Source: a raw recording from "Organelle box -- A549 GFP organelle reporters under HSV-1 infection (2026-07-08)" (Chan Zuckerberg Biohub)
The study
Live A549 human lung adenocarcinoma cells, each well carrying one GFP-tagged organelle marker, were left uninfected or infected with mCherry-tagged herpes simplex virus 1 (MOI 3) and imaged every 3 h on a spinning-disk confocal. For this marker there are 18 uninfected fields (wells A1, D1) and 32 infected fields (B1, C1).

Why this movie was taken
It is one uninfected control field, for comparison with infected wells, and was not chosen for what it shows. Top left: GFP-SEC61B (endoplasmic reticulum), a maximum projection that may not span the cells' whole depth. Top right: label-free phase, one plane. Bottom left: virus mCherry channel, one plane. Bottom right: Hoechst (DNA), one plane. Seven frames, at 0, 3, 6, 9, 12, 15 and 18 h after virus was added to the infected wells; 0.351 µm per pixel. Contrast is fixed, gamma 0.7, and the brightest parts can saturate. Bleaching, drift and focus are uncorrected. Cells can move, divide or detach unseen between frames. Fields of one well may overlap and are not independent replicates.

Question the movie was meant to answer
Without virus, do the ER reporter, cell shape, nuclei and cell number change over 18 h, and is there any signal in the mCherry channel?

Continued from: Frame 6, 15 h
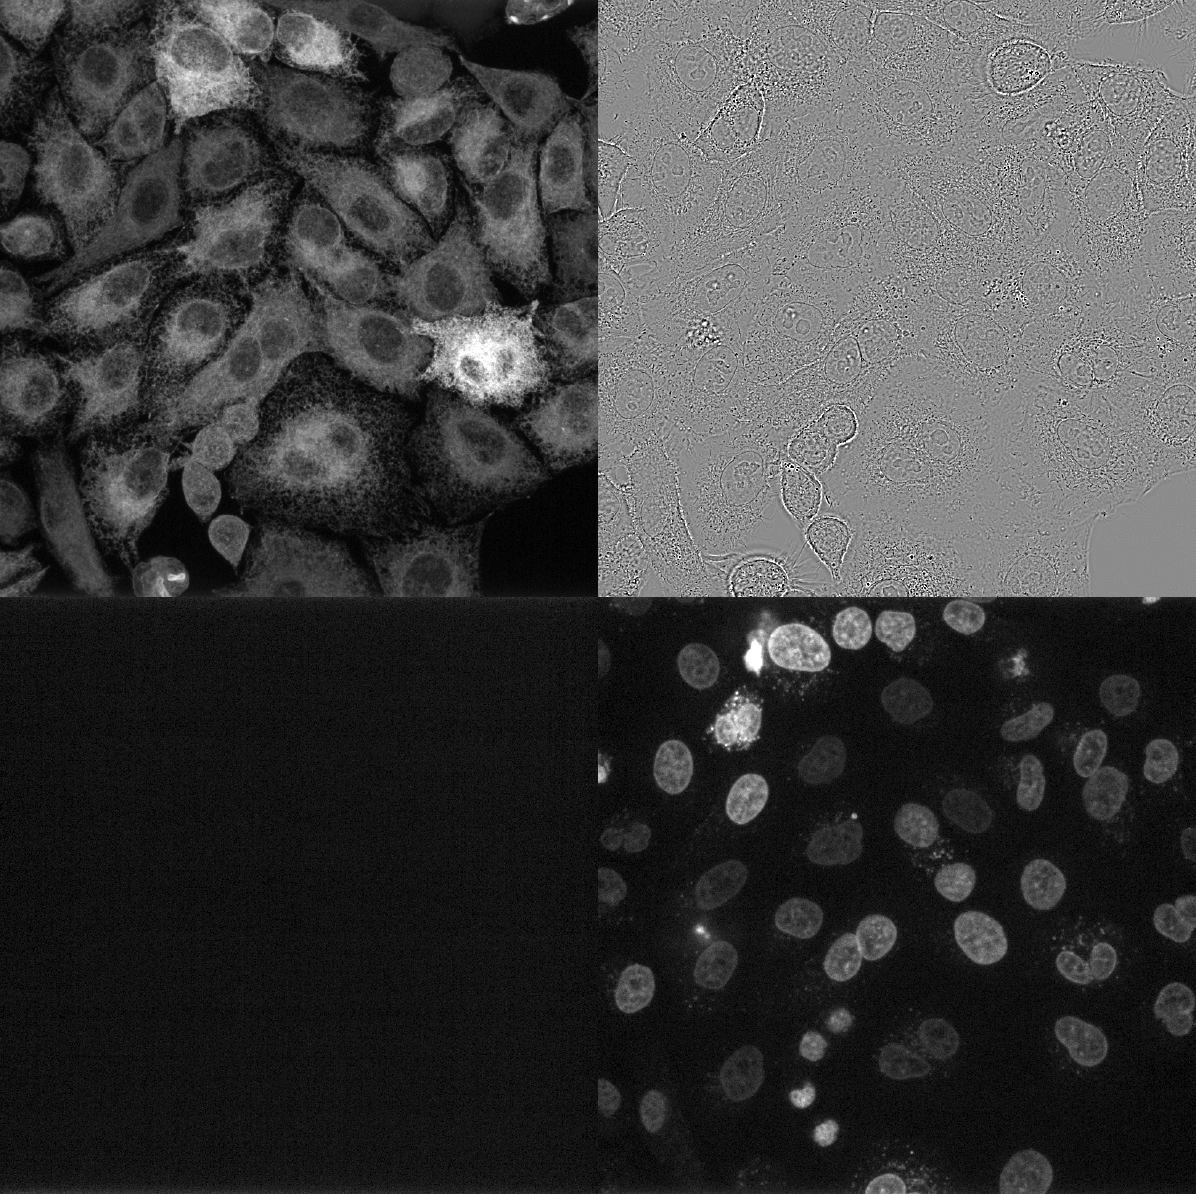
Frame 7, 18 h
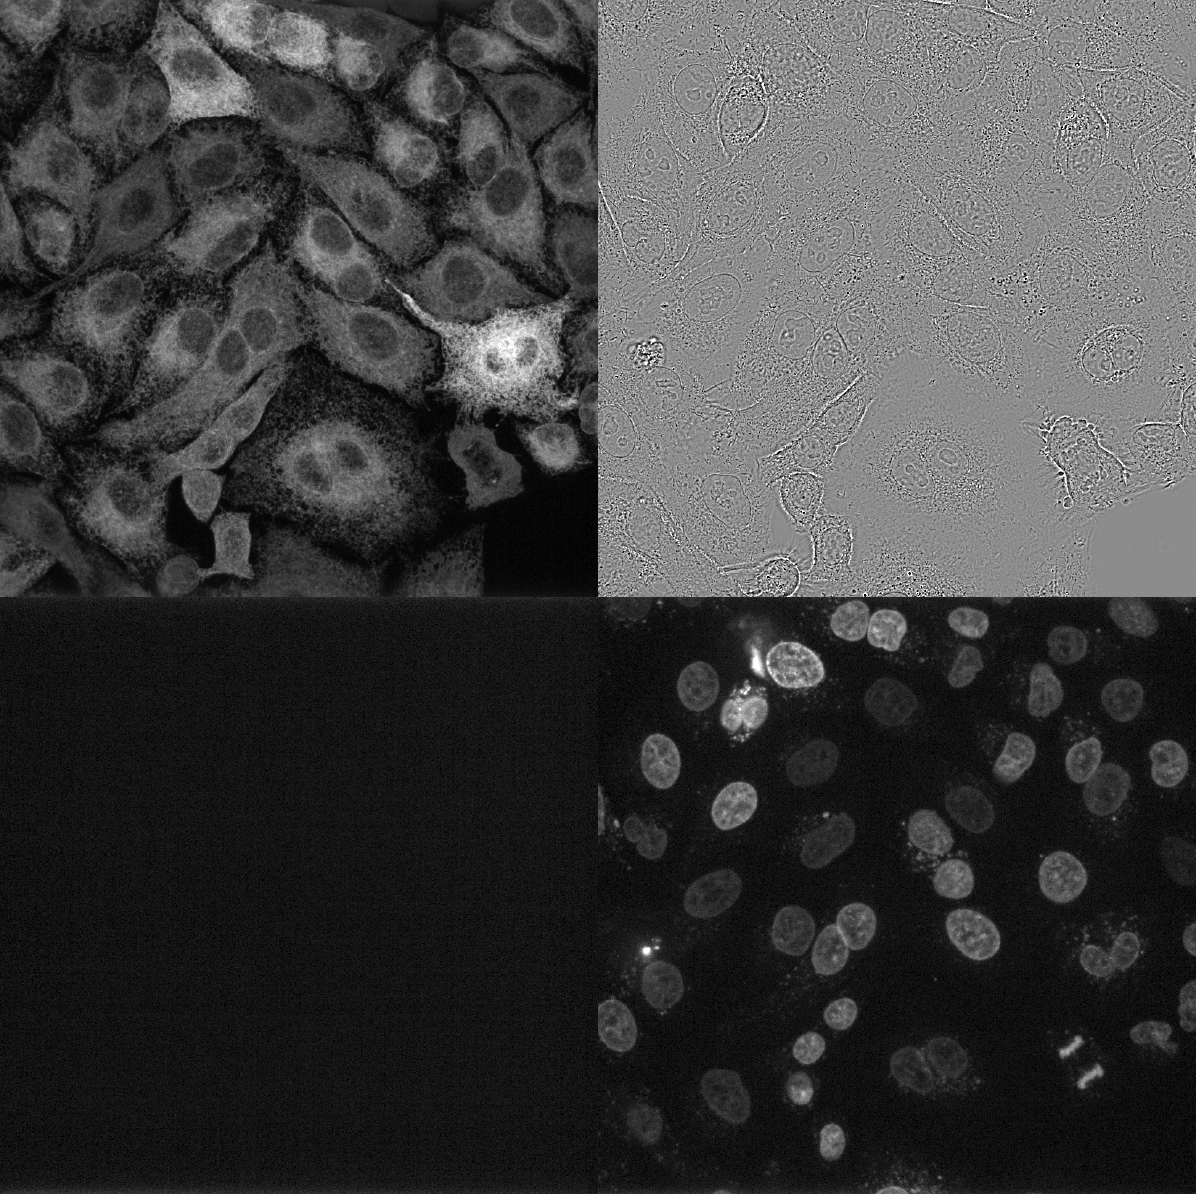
The culture is still proliferating at 18 h. At the free edge beside the broad cell, a cell with one large, bilobed interphase nucleus has entered mitosis and now has two parallel chromosome plates about 12 µm apart, the first clear anaphase here. SEC61B is even through its cytoplasm and reduced around and between the chromosomes, although the cell keeps an angular outline, so mitotic ER reorganisation does not need complete rounding. The rounded cell at upper right has probably divided, since two smaller cells now flank its former place. The rounded cell at the lower edge has lost its bright SEC61B bars and is now smaller, with a nuclear rim, probably a daughter rebuilding its envelope.

The two persistently round cells beside the broad cell have elongated together, with smooth nuclei grown to about 100 µm², so slow respreading now fits better than decline. Of the neighbouring pair, one has flattened and one stays compact.

The two nuclei that came together near the centre still touch within one ER sheet, which makes chance overlap of passing neighbours less likely. The brightest binucleate cell has extended an ER-filled process beyond its former edge. Apart from dividing cells, ER remains reticular and perinuclear, and mCherry has stayed at background throughout. In this field, rounding, condensed chromatin and ER rearrangement therefore need not indicate infection.

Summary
This uninfected A549 culture kept migrating, dividing and filling open space. Its ER reorganised mainly when cells moved or divided. At 0 h, GFP-SEC61B marked dense perinuclear ER, many nuclear rims and a lacy periphery in spread cells. By 3 h, an elongated cell had apparently broadened, and by 9 h a broad cell had narrowed behind a long process, so the network follows changing cell shape.

Two small nuclei that doubled in area by 3 h were probably newborn daughters. From 6 h, large cells were replaced by smaller pairs, implying unseen mitoses. At 12 h, one cell had a metaphase-like plate from which SEC61B was depleted; at 15 h two daughters with interphase nuclei occupied its place. At 18 h, an angular cell was in anaphase. Small cells beside the broad binucleate cell respread slowly. Condensed DNA fragments in a vesicle clump, in focus from 9 h, and a second deposit from 12 h probably mark baseline death. Most cells ended in interphase with reticular ER.

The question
Partly. The interphase ER pattern stays reticular and perinuclear from 0 to 18 h, while individual cells rearrange it during migration and mitosis (12, 15 and 18 h). Total SEC61B signal over the field is nearly constant, while reporter-positive area grows from about 65% to 86% and mean signal per covered area falls by about a fifth, so the reporter is probably spread over more area rather than lost; bleaching and changing expression cannot be excluded. Cell shape changes continually, and little open space remains by the end. Nuclei remain mostly smooth or lobed, with mitotic figures at 12 and 18 h and a probable one at 15 h. Hoechst dims by about a third, as it does at least as strongly in two other control fields, so this is not a change in these nuclei alone. Nuclear number rises only modestly, from just under 50 to between 50 and 60, but edge traffic, overlapping nuclei and one Hoechst plane prevent a firm count. Division is clear; net growth and death rate are not. No cell-associated mCherry signal is visible: cells stay within about one grey level of cell-free areas, as in two other control fields, whereas an infected field rises clearly from 9 h. One field cannot represent all 18.

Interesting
1. Hoechst specks surround certain nuclei throughout, also in the other well and another field of this one. A speckled cell near the centre appears to have given two daughters by 15 h, with specks still nearby. They may be dye in lysosomes, mitochondrial DNA, other cytoplasmic DNA or mycoplasma. Presence: confident; identity: unknown. Test with LysoTracker, mitochondrial DNA labelling and mycoplasma PCR.

2. Some rounded or dividing cells concentrate SEC61B in bright patches or straight bars: beside the metaphase plate at 12 h and in the lower-edge cell at 15 h, gone from that cell by 18 h. A condensed-chromatin cell in the other control well shows bars too, so they need no virus. They could be stacked ER sheets, or a product of tagged-protein overexpression. Presence: confident; structure: a guess. Test with z-stacks, electron microscopy and an untagged ER marker.

3. Two separate nuclei near the centre came together by 9 h and stayed in contact in one ER sheet to 18 h, while the broad binucleate cell persisted without visible division. Fusion, a pre-existing binucleate cell or stable overlap could explain the pair; the broad cell may be polyploid and slow-cycling or arrested. Persistence is fairly certain; the causes are guesses. Test with a membrane marker, faster imaging, a FUCCI cell-cycle reporter, EdU and senescence markers.

